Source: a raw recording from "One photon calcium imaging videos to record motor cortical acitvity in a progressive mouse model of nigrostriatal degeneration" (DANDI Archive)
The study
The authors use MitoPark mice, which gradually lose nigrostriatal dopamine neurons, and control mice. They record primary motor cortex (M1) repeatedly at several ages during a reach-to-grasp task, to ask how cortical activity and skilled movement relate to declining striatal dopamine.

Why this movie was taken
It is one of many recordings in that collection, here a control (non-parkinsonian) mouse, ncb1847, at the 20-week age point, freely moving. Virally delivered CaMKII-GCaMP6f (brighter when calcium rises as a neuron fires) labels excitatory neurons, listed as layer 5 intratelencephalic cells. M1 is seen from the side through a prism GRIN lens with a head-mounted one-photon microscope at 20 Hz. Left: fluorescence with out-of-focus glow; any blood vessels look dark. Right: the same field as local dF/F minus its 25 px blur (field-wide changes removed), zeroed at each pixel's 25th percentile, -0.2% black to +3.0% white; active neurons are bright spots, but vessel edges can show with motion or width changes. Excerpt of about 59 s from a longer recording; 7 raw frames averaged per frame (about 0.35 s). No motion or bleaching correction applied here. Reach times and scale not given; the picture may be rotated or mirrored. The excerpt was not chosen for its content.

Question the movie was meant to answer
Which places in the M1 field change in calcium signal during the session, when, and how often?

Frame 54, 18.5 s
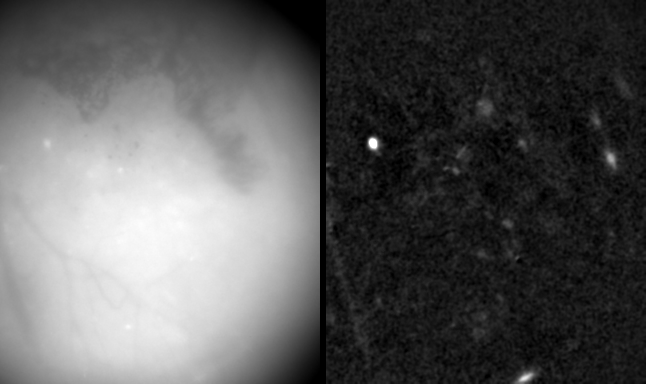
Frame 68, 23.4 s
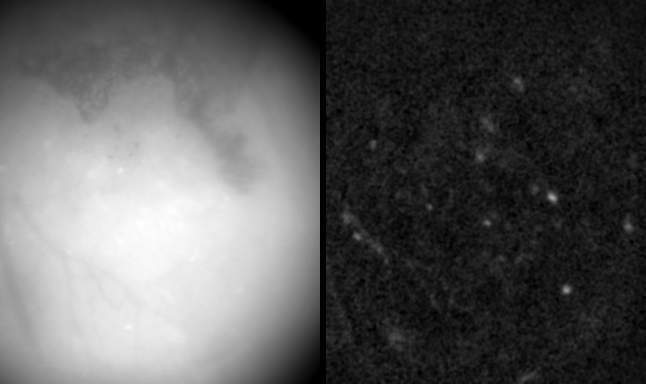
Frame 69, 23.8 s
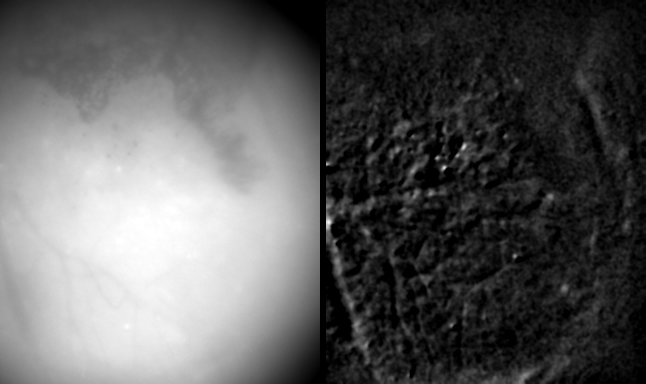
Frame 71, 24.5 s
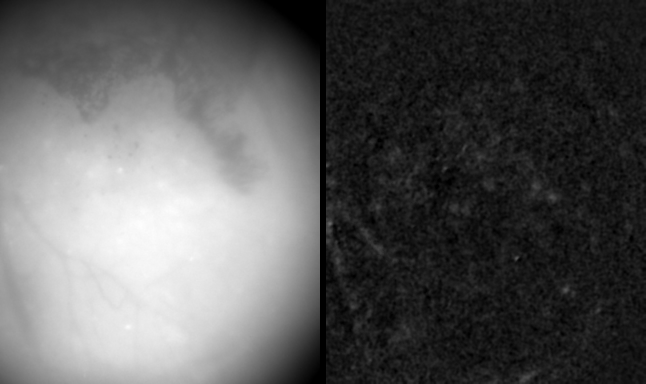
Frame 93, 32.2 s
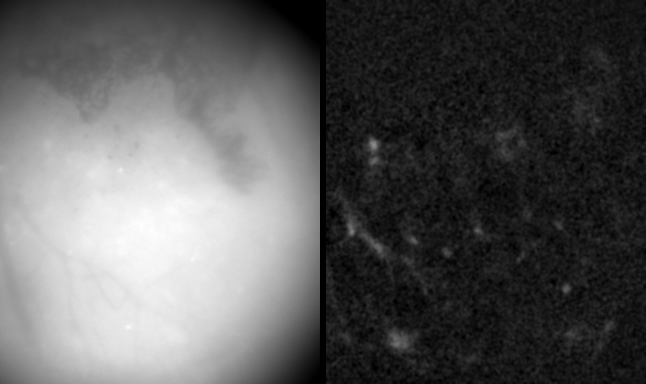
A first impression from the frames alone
A presumed dendrite lights only in the two largest events and goes dark while the soma stays bright. In the frames, the process follows the same path at 16.1-17.8 and 53.2-54.9 s and disappears within about 1 s of the somatic peak. The weaker events at 10.1 s and 46-50 s show no comparably clear process, although the soma is bright. In other work, back-propagating spikes and dendritic regenerative events both bring calcium into dendrites, and dendritic calcium can decay faster than somatic calcium. Inference: dendritic entry may need strong or high-frequency firing, or the thin process may just pass the detection limit only in the largest events.

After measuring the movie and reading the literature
A neuron's thin branch fades before its body
In one mouse motor-cortex neuron, a thin branch brightened in four of the cell body's calcium events, not just the two largest, and its signal followed the rise in the body and tended to fade sooner, as expected for a thin dendrite, although no single event proves the faster fading.

One neuron in this motor-cortex field has a thin process about 90 pixels long heading toward a vessel. It is real: traced separately in two events, its path agrees to 0.4 px, and it follows the soma better than any of 147 circular shifts (0.61 against at most 0.30) or 42 displaced paths (0.59 against at most 0.42).

The claim that it lights only in the two largest events fails. It exceeds the null in 4 of 11 event windows, two of them medium (frames 28-31 and 132-136), with graded signals. One more window is borderline; six do not exceed the null, two of those with motion.

The claim that it goes dark while the soma stays bright holds as a description. In frames 54-58 the process is at baseline with the soma at 2.19% dF/F; in 160-166, with the soma at 1.27%. But whether it decays faster is less certain than it looks. It halves sooner in 4 of 4 events in both panels, yet a scaled-down soma with real noise gives halving as early with P 0.06 to 0.28, so no event is decisive alone. The loss is of contrast: the line did not dim in frames 54-58, its flanks brightened. Without background correction of the soma, 2 of 4 events tie. Fixed texture kept its contrast, so defocus is not the cause.

The best support is out of sample. Soma level fitted in one half of the clip predicts the process in the other poorly (R2 0.06 and 0.27); a linear low-pass of inferred somatic drive predicts it well (0.49 and 0.58). So the process follows the rise of somatic calcium. The simple reading is a thin dendrite filled by the same firing and cleared sooner (about 68%). Against it, the filter over-predicts late phases, notably frames 54-58, and a squared drive predicts slightly better; reduced entry during continued firing remains possible (about 13%), as do equal kinetics with noise (about 10%). The cause is untested: spikes were not recorded, and a dendrite cannot be told from an axon. This is one cell.

None of five other movies gave a convincing repeat, and 0 of 2 candidates passed a split-half test that this neuron passed. The source paper extracts cell traces and, in the passages read, analyses no dendrites. Two-photon work in visual cortex layer 5 already states that somatic calcium is slower than dendritic calcium and that small events drop out along the dendrite (PMC6974354). What remains is an ordinary example in a new setting.

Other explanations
1) Dendritic entry favours onset bursts, or backpropagation wanes during continued firing, beyond faster clearance (about 13%). For: the late shortfall above; squared drive predicts held-out halves slightly better than linear (0.52 and 0.66 against 0.49 and 0.58). Against: small gain, four events, and flank brightening or slow somatic out-of-focus light could give the same shortfall.
2) Equal kinetics with noise and a detection limit (about 10%). For: 0 of 4 events reject it alone; ties in 2 of 4 when the soma is not background-corrected. Against: process shorter in 4 of 4 with the corrected soma, and soma level predicts poorly out of sample.
3) All-or-none regenerative event only in the two largest (about 3%). Against: two medium events also light it, with signals 11.3, 11.9, 16.4, 24.4 for somatic peaks 1.55, 1.72, 3.04, 3.85%.
4) Motion, defocus, saturation or projection artefact creating the fading (about 4%). Against: stable texture, sub-pixel shifts, unsaturated left panel agrees. For: contrast loss coincides with brighter flanks.
5) Another cell's neurite or a capillary along the same line (about 2%). Against: soma-locked; no matching dark line in the mean left image.

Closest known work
Nearest: PMC6974354 (opened), two-photon GCaMP6s imaging of soma, trunk and tuft of V1 layer 5 neurons in awake mice. Same: coupled transients, smaller somatic events lost more often along the dendrite, and the statement that 'the rise and decay kinetics of calcium events were slower in the soma than in the dendrites'. Differs: V1, head-fixed, identified compartments, many cells. What is left as new here is only the setting: one M1 cell, one-photon, freely moving.
PMC9795003 (opened): cultured hippocampal neurons, Fura-2; faster dendritic rise and larger, slower somatic responses. Different preparation.
PMC5504123 (opened): layer 5 basal dendrites; a high-frequency component can boost dendritic calcium in thick-tufted cells. Relevant to rival 1; no somatic decay comparison in the passages read.
PMC13475495 (abstract only): CA3 apical dendrites and soma during navigation; generally synchronous, with regenerative events.
PMC13252005 (opened): source paper; no dendrite analysis in the passages read.

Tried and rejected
My first draft called the faster decay clear in all four events, resting partly on a bootstrap over path segments. That bootstrap ignores shared noise; the equal-kinetics simulation does not support significance in any single event, so the claim was narrowed. In-sample fits (level 0.24, quadratic 0.28, square root 0.18, linear filter 0.60) are superseded by held-out fits (level plus square 0.12 and 0.13). Frames with motion were excluded from fits. Defocus was rejected by texture contrast. The first other-movie display had poor contrast and was replaced. Could not be run: 20 Hz onset order, spike rate, optical sectioning, matching the neuron to the 18-week movie. Could the processing have made it? The 7-frame average blurs timing below 0.35 s. The 25 px blur subtraction, percentile zeroing and clipping distort amplitudes but are absent from the left panel, which agrees. One-photon projection can overlay other neurites and adds background. The 59 s excerpt gives few events.

